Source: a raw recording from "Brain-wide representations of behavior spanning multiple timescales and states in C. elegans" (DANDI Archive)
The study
The authors image calcium in neurons across the head of freely crawling adult C. elegans while measuring locomotion and feeding, and ask how neurons represent behaviour, over which timescales, and how this depends on the animal's state.

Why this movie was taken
It is one of many recordings made for that purpose, not chosen for what it shows. A young adult (NeuroPAL strain SWF702) crawls without stimulus; a stage tracks its head under a spinning-disk confocal. Spots are neuronal nuclei, not identified here. Left: GCaMP (brighter with calcium) as recorded, turning with the head. Top right: the same, centred and rotated to hold the head roughly still. Bottom right: calcium-insensitive red nuclear markers, aligned alike; changes shared by both right panels are motion or focus. 100 volumes, 0.6 s apart (0 to 59.57 s), are an excerpt of about 16 min (volumes 635-734 of 1600). Pixels are 0.36 µm. Maximum projection hides depth and overlaps nuclei; fast movement smears them; contrast is fixed; bleaching is uncorrected; the picture may be rotated or mirrored. Separately measured behaviour: reversals at 15.0-25.8 and 50.5-54.7 s; pumping 0 to 0.3 per s.

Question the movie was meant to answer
Does GCaMP brightness in any nuclei change independently of the red markers, and does any change relate to the animal's behaviour?

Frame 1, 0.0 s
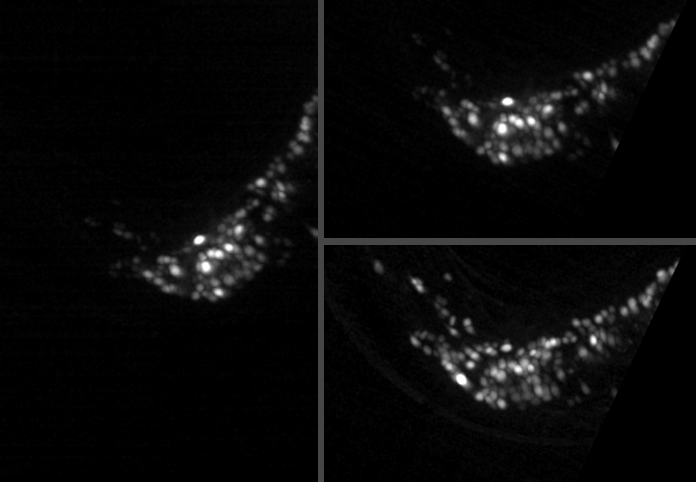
The brain of a crawling *C. elegans* is on view as neuronal nuclei: sparse ones toward the nose, probably sensory or pharyngeal neurons, densely packed head ganglia around the nerve ring, and a file trailing back along one side. That file is probably the retrovesicular ganglion leading into the ventral cord, which would make the concave side ventral and the present bend a ventral one.

Sensory neurons and interneurons exchange signals in the nerve ring. Command interneurons and head motor neurons then set crawling direction and head bending, while a largely separate pharyngeal circuit drives feeding. Calcium entering active neurons brightens GCaMP. In other recordings, sets of neurons rise together during reversals and others during forward movement, so the reversal due at 15 s tests whether any nuclei here follow direction.

For now the worm is not reversing, and it hardly pumps, so it is scarcely feeding. GCaMP is uneven: a nucleus on the concave margin of the ganglia and several in their middle outshine their neighbours. The concave-side nucleus is only moderate in the red marker, while the brightest red nucleus, on the opposite edge nearer the nose, is unremarkable in GCaMP. This mismatch could reflect high calcium or simply different reporter expression; only changes over time can separate them.

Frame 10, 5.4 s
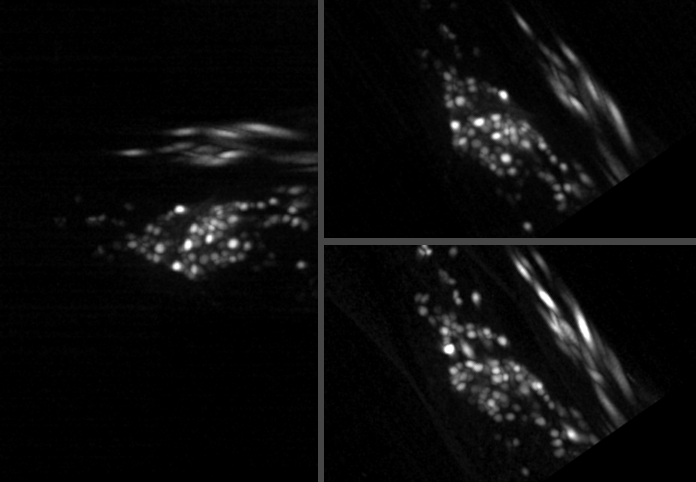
The worm keeps crawling forward: its head swings out of the presumed ventral bend, straightens by about 2.4 s and bends the other way by 3.6 s. By 4.8 s that bend lies farther back while the nose begins to return, as expected when head motor neurons alternately drive dorsal and ventral muscle and each bend passes tailward.

Calcium probably rises in three neurons meanwhile. A nucleus toward the rear of the ganglia brightens about threefold between 2.4 and 4.8 s. One near the front of the margin opposite the file, and one in the central region, climb about as much by 5.4 s. Red changes far less in all three. They rise together while the head bend reverses and forward speed increases, so a shared drive linked to forward crawling fits better than one bend phase, although a single episode cannot prove it. The concave-side nucleus and the frontmost bright central one stay bright, while others in the central group become less prominent. The dip in the concave-side nucleus at 3.0–3.6 s also appears in red.

Streaked nuclei arriving beside the head probably belong to the worm's own tail or body sliding past. They appear in red too, so they are not calcium events, and they probably caused the sudden misrotation at 5.4 s.

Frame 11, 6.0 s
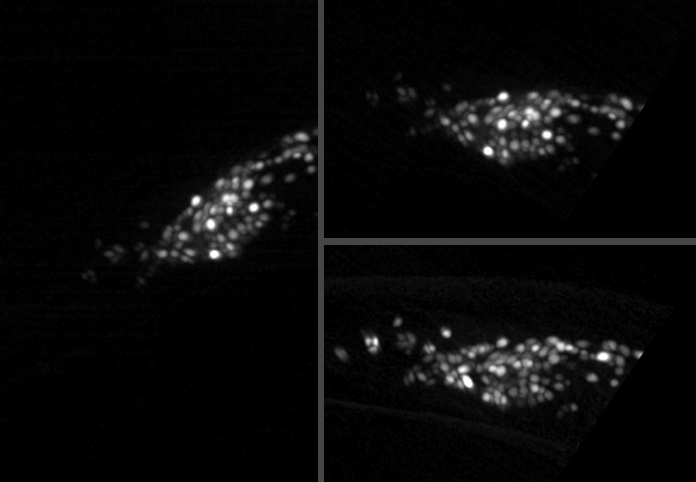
The worm is still crawling forward, and its head turns through roughly 30° in 0.6 s without a strong new bend within the ganglia. The neighbouring stretch of body has slid out of view and head alignment recovers with it, which fits the earlier reading that those streaked nuclei caused the misrotation.

Neuronal activity changes little across this turn. The three neurons that brightened over the preceding seconds, at the rear, in the centre and on the margin opposite the file, all stay bright without a matching change in red, so a sustained calcium rise is now more likely than a momentary effect of head position. The concave-margin nucleus and the frontmost bright central one also persist. Signal that holds through a rapid turn suggests these cells are not tied to each head movement, although slow GCaMP decay could hide brief changes. The central cluster looks denser, probably from overlap.

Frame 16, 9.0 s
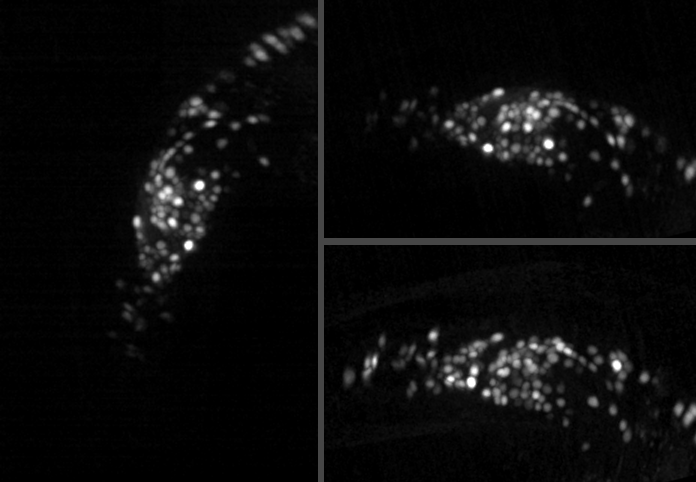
The worm is still not reversing, and its head completes another alternation. It bends toward the side of the trailing file (presumed ventral) at about 7.2 s, straightens by 7.8 s, then curls strongly the other way by 9.0 s, putting the file on the outside of the curve. Head motor neurons probably relax one muscle side as they drive the other.

The rear neuron stays among the brightest through both bend directions, while its red counterpart remains weak. The nucleus on the margin opposite the file and the central one that rose with it hold steady too. Three cells staying bright together through opposite bends strengthens the case for sustained activity and argues against a signal locked to one bend phase. The nucleus on the file-side margin dims by 9.0 s, but its red counterpart dims by a similar fraction, so little of this need be calcium.

This sustained activity accompanies steady forward crawling, so it could reflect direction, speed or internal state. Smearing and overlap make smaller flickers in the central cluster unreliable.

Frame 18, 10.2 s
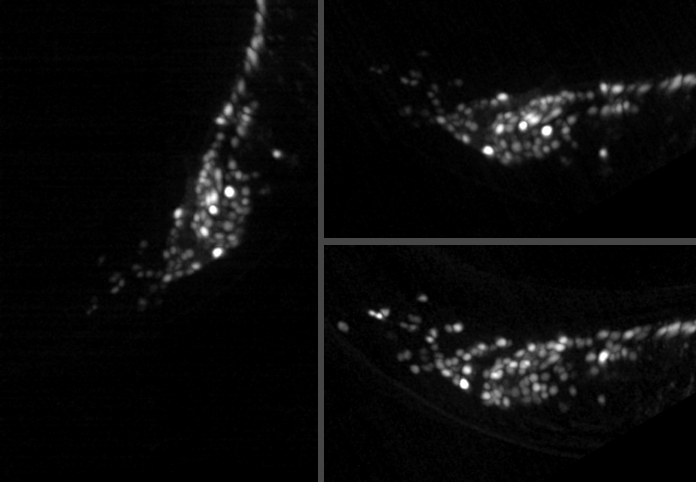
The worm keeps crawling forward and its head swings back within about 1.2 s: the strong curl relaxes by 9.6 s, and by 10.2 s the nose points toward the file side (presumed ventral). Ventral head muscle is probably now driven and dorsal muscle released. The bend reaches the front of the ganglia while the body behind straightens, fitting a wave that starts at the head.

No neuron shows a clear new calcium change in this swing. An isolated nucleus behind the ganglia, on the side away from the file, brightens, but its faint red counterpart strengthens at least as much, so depth or focus explains it. The cell was already as bright at 1.2–3.6 s and at 7.2 s, so it has been active, with fluctuations, through opposite bends. The prominent central nucleus has likewise been bright since about 5 s and simply stands clearer of its neighbours now.

The rear nucleus and the one on the margin opposite the file stay bright despite the reversed bend, so their activity still looks sustained rather than phase-locked. The file-side nucleus shows no further fall.

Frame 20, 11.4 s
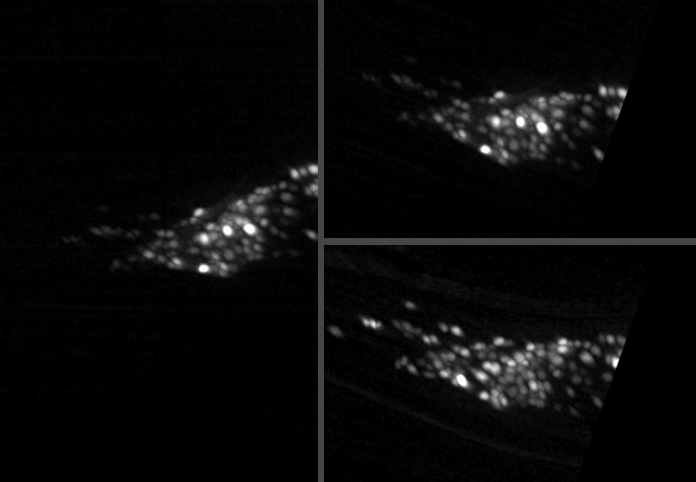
The worm is still crawling forward, and its whole head swings through roughly 40° in 1.2 s. Most of this is reorientation, because the bend toward the file side is kept or slightly relaxed within the ganglia. Head motor neurons and the body wave behind probably share in the swing, but most of the trailing file leaves view, so the body's part cannot be judged.

The isolated neuron behind the ganglia loses about a third of its GCaMP signal from 10.2 to 11.4 s while its faint red counterpart holds. Its calcium has therefore probably fallen part of the way from the raised level it has kept, with fluctuations, since 1.2 s, although it ends close to the edge of view.

The central neuron that stood out at 10.2 s remains bright, as do the rear neuron and the one on the margin opposite the file. Their persistence through another fast swing favours sustained activity over bend-locked signals. The more anterior central nucleus, bright since the start, is beginning to weaken slightly, but the nuclei there have shifted and overlap, so this is uncertain.

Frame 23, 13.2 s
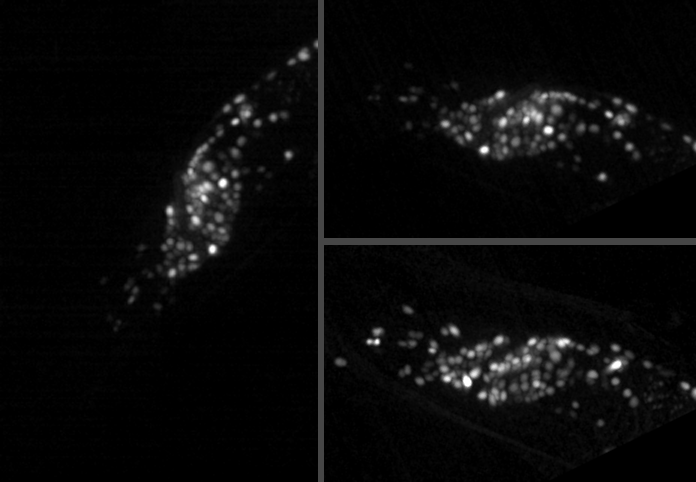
The worm is still not reversing, but its posture changes from 12.0 s: the neck bends away from the file, leaving the presumed ventral side on the outside of the curve, while the nose keeps a slight tilt toward the file. This shallow S fits dorsal muscle contracting behind a head whose ventral bend is relaxing. The head also reorients faster, with its largest turn just before 13.2 s.

The prominent central neuron holds its brightness until 12.6 s and dips only at 13.2 s, when shifted, streaked neighbours crowd it, so a calcium loss is not established. The rear neuron and the one on the margin opposite the file stay bright. The more anterior central neuron and the file-side margin neuron, both brightest at the start, have instead been fading slowly by more than red. Activity in the ganglia is therefore diverging rather than changing together before the reversal.

The isolated neuron behind the ganglia recovers by 13.2 s with its red counterpart unchanged, so its calcium fluctuates within a raised level rather than decaying.

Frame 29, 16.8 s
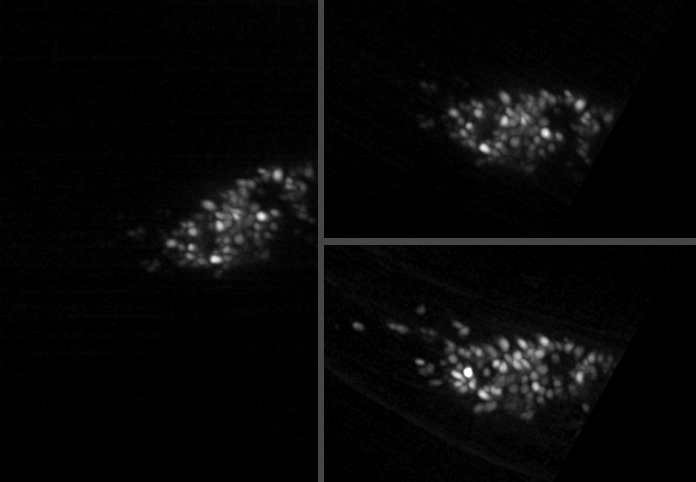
The worm switches from forward crawling to backing up, with the measured reversal beginning at 15.0 s. Just before it, the nose bends sharply toward the file side at 13.8 s and relaxes by 14.4 s; no comparable head bend follows. In touch-evoked backing, tyraminergic motor neurons suppress exploratory head movements [PMC3614513], so this may be similar, though 1.8 s is short. By 16.8 s the neck curves away from the file close behind the ganglia, as if a bend were travelling headward in the reversing body.

The prominent central neuron probably begins to lose calcium at reversal onset. It is among the brightest at 14.4 s, weaker at 15.0 s and about half as bright by 16.8 s, while red falls by roughly a third amid blur, so only part of the drop can be trusted. It had been bright throughout forward crawling, which makes it a candidate forward-active cell; other work finds such sets, for instance AVB and RIB [PMC8570696]. The rear neuron dims slightly but stays prominent. The neuron opposite the file dips at 16.2 s together with red. No neuron clearly switches on, though slow GCaMP rise could hide early reversal activity.

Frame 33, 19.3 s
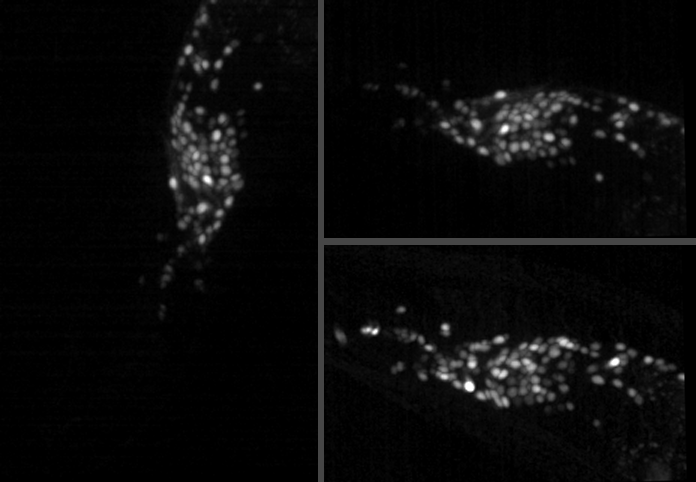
The worm is about 4 s into its reversal, and neuronal activity near the nerve ring now shifts. The neurons that stayed bright through forward crawling decline together. The one on the margin opposite the file fades in steps to 18.7 s, with a smaller loss in red. The central neuron that weakened at onset falls further. The rear neuron, still prominent, drops by about a fifth from 16.8 s. A shared fall fits suppression of a forward-active set by the reversal circuit.

A different, more anterior central neuron, bright at the start of the movie and faded since, brightens from about 18.1 s and becomes the brightest in the ganglia by 19.3 s. Its red counterpart brightens too, but less, so part of the rise may be depth. Opposite trends in nearby cells nevertheless argue for calcium rather than focus alone, and make this the best reversal-active candidate so far.

Posture also changes: the head and neck bend toward the file side by 18.1 s, then the neck curves away by 19.3 s while the nose keeps its tilt. That fits body bends arriving from behind during backing, so bending remains an alternative explanation for these trends.

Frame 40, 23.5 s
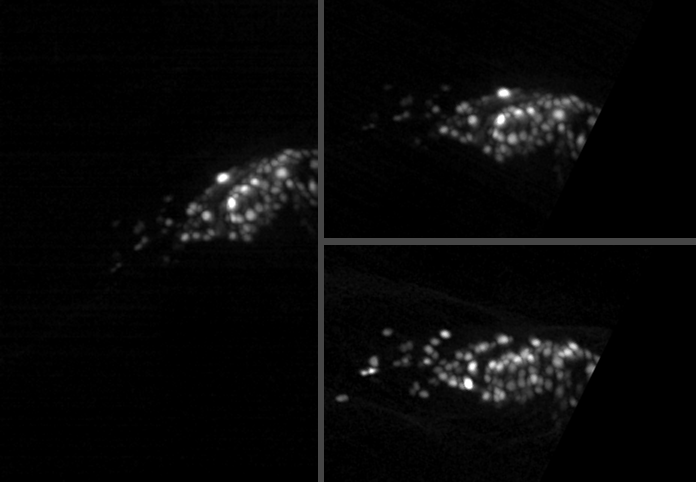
The worm is still reversing, and a second neuron now joins the reversal-active candidate. The file-side margin neuron, which had faded during forward crawling, brightens steadily from about 19 s and by 23.5 s rivals or exceeds the central neuron, while red rises much less. The central neuron remains bright, strengthening its link to backing. Both probably receive shared reversal drive. Both were also bright at 0 s, which could be left over from an unseen earlier event. A third neuron, between the central one and the margin opposite the file, rises by about a third at 20–21 s with little red change and holds that level.

The neck meanwhile curves strongly away from the file. The margin neuron was also bright during the opposite bend at 0 s, so bend direction alone does not explain it.

The isolated neuron behind the ganglia flares at 19.9–20.5 s, but its faint red counterpart nearly doubles at the same moment, so most of the flare is depth and only a small calcium rise is likely. The row of brighter central nuclei at 21.7–23.5 s partly appears in red, so crowding contributes.

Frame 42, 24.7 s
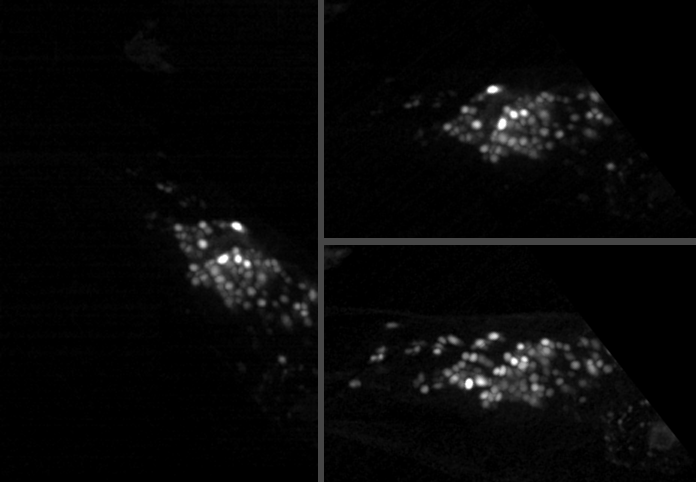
The worm is within about a second of ending its reversal, and its posture is unwinding. The strong neck bend away from the file relaxes by 24.1 s, and by 24.7 s the ganglia lie much straighter, their rear nuclei spread apart where they had been crowded. The whole head swings through roughly 70° in 1.2 s, probably as the body wave passes through the neck and muscle on the two sides exchanges roles.

The two reversal-active candidates, the file-side margin neuron and the central neuron, stay the brightest through this swing without a matching gain in red. Their activity therefore follows neither bend nor head angle closely, which strengthens the link to backing. Two nuclei just behind the central one become more distinct, but their red counterparts brighten too, so regrouping or depth largely explains them.

The rear neuron no longer stands out. It has dimmed progressively through the reversal to about 40% of its level at 16.8 s, whereas red has lost only about a third, so its calcium has probably fallen. That would make it a forward-active cell that backing suppresses.

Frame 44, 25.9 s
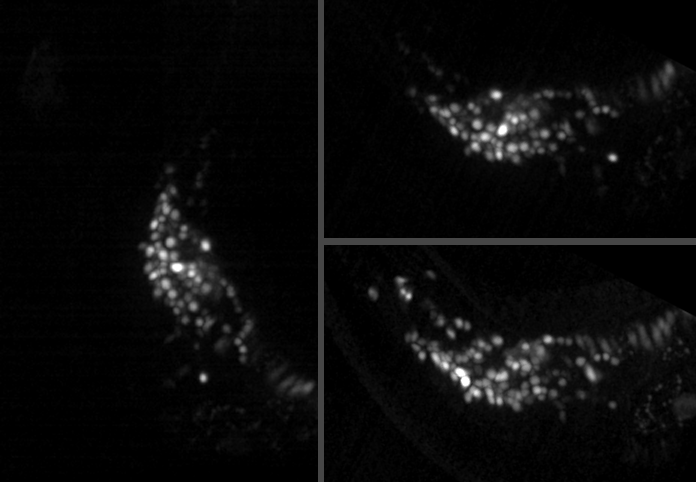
The worm ends its reversal, measured at 25.8 s, by bending its head toward the file side. The ganglia are nearly straight at 24.7 s, begin to curve by 25.3 s, and by 25.9 s the nose and front of the ganglia curl strongly that way. If the file is ventral, this fits the ventral turn that often follows a reversal in *C. elegans*, with ventral head motor neurons and muscle taking over; whether it becomes a full reorientation is not yet visible. Streaking of the trailing file in both markers shows that the body behind is moving fast.

Both reversal-active candidates remain active as backing ends. The central neuron stays brightest. The file-side margin neuron dims sharply at 25.3 s and partly returns by 25.9 s, but its red counterpart falls even more, so this is depth or focus rather than lost calcium. Continued brightness may reflect slow GCaMP decay.

The isolated neuron behind the ganglia also brightens by 25.9 s, but red rises in proportion, so no calcium event can be claimed. Brighter nuclei along the outer curve also appear in red, so crowding largely explains them.

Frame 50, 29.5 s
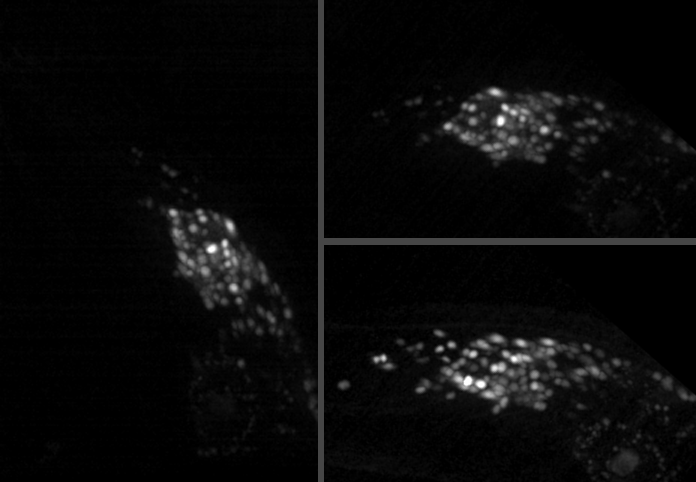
The worm leaves its reversal without a deep turn. The head bend toward the file side unwinds within about 1.2 s, and from 27.7 s the neck curves away from the file, so the expected full ventral turn does not develop. This fits a return to forward crawling, with dorsal neck muscle probably taking over.

The two reversal-active candidates do not switch off. The central neuron is still brightest at 29.5 s. The file-side margin neuron flickers, but red flickers with it, so its calcium probably stays raised. Nearly 4 s after backing ended, GCaMP decay alone is a less comfortable explanation; their activity may outlast reversals or follow a slower state. The rear neuron meanwhile begins to regain brightness.

The isolated neuron behind the ganglia fades from 27.1 s to about a quarter by 29.5 s, while red loses much less. This is its lowest level so far and its clearest calcium change: a long raised period ends. A nucleus on the margin opposite the file is bright at 26.5–27.7 s, but it lies farther back than the one that faded during backing and is probably another cell; the forward candidate itself has not clearly recovered.

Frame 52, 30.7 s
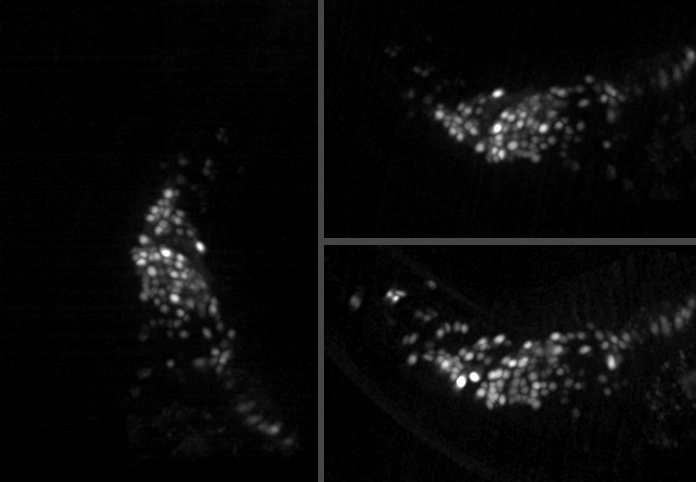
The worm is not reversing, and its head swings into a new bend toward the file side. The nose begins turning that way at 30.1 s, and by 30.7 s the front of the ganglia has followed, putting the file on the inside of the curve. This reverses the neck bend seen at 29.5 s and fits forward crawling, with ventral head muscle probably taking over. The bend also opens a nucleus-free band across the ganglia, probably the nerve ring, where axons rather than cell bodies lie.

Both reversal-active candidates stay bright about 5 s after backing ended. The file-side margin neuron dips during the fast swing and then stands out strongly, but red rises in parallel, so the apparent gain is mostly geometry. Activity that outlasts reversals remains the simpler reading.

The rear neuron is prominent again by 30.7 s, more than twice its brightness at 24.7 s, and outpaces its red gain. Falling during backing and recovering afterwards is what a forward-active cell would do. The isolated neuron behind the ganglia stays dim.

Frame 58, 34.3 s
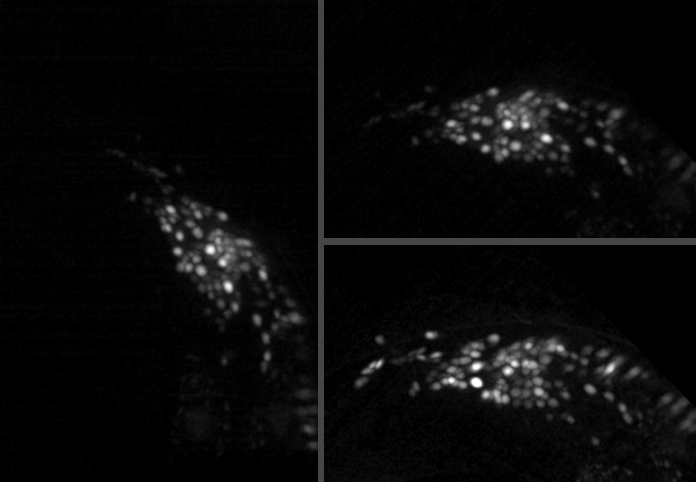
The worm crawls on without reversing, and its head bend changes sides. The bend toward the file lessens until the ganglia lie nearly straight at 32.5 s. By 34.3 s the neck curves away, with the file on the outside and the nose swinging fast over the last 1.2 s. Dorsal muscle is probably taking over from ventral as the body wave passes.

The two reversal-active candidates now part. The file-side margin neuron dims sharply by 31.3 s, but its red counterpart falls by a similar fraction, so that step is mostly geometry. By 34.3 s GCaMP has lost more than red, so a gradual calcium decline some 8 s after backing is likely. The central neuron is still among the brightest, so lasting post-reversal activity now rests mainly on it.

The rear neuron keeps gaining, clearly so at 34.3 s with steady red. A central nucleus between it and the lingering reversal candidate brightens as well. Both gains through opposite bends fit renewed forward drive.

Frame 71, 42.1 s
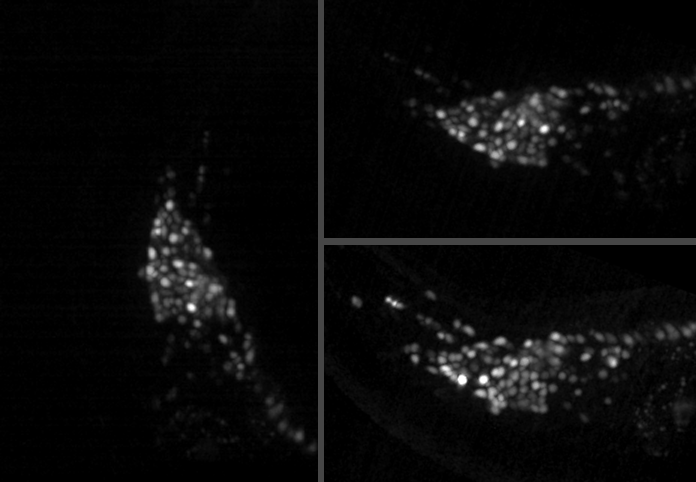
The worm keeps crawling without reversing, and its head swings are gentler than earlier. The bend away from the file relaxes by 35.5 s, and the neck stays nearly straight for several seconds. By 42.1 s the ganglia and the body behind curve toward the file, probably as ventral muscle takes over.

The central reversal-active neuron now loses its lead. It is still bright at 35.5 s but only moderate from 38.5 s, with no comparable red loss, although shifting neighbours leave some doubt. A fall some 12 s after backing ended suggests activity that outlasts the reversal and then subsides, rather than a permanent change. The rear neuron is now brightest. A nucleus between the two, weak in red, stays bright: it sits where the prominent central neuron lay before it faded at the first reversal's onset, and is probably that cell, recovered. Forward-active cells are therefore high as the reversal candidate subsides.

The file-side margin neuron remains modest even in the new bend toward it, which weakens bending as the explanation for its earlier peak at 30.7 s. The isolated neuron behind the ganglia stays dim.

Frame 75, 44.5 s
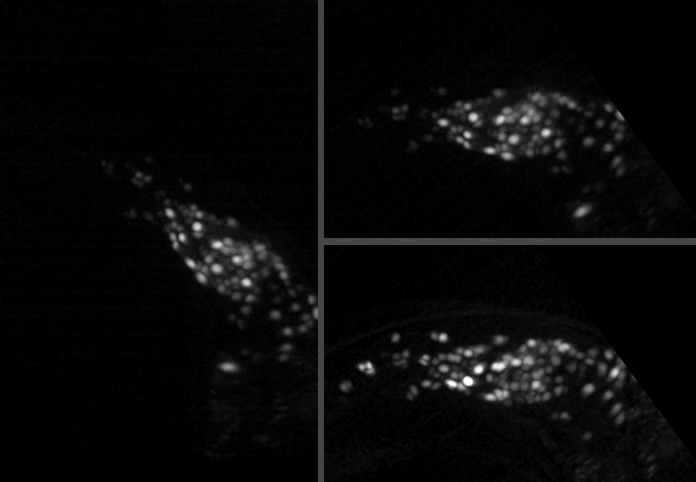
The worm keeps crawling without reversing, and its bend switches sides again. The curve toward the file straightens by 43.3 s, then by 44.5 s the neck and body just behind the ganglia curve away from it, leaving the file on the outside. Dorsal muscle is probably taking over from ventral as the head swings fast.

A new bright GCaMP spot appears behind the ganglia, near the body edge away from the file. It is a faint haze at 42.7 s, sharp and bright by 43.3 s and still bright, though streaked, at 44.5 s. This is not the isolated neuron followed so far: that nucleus and its red counterpart are still visible nearer the ganglia, and it stays dim. The new spot has no red counterpart at all, so it may not be a neuronal nucleus, and no marker separates a calcium rise from a structure moving into the imaged depth. The haze beforehand favours the latter. It cannot be counted as neuronal activity.

The rear neuron stays prominent, dimming somewhat at 44.5 s. The central and file-side reversal candidates remain modest.

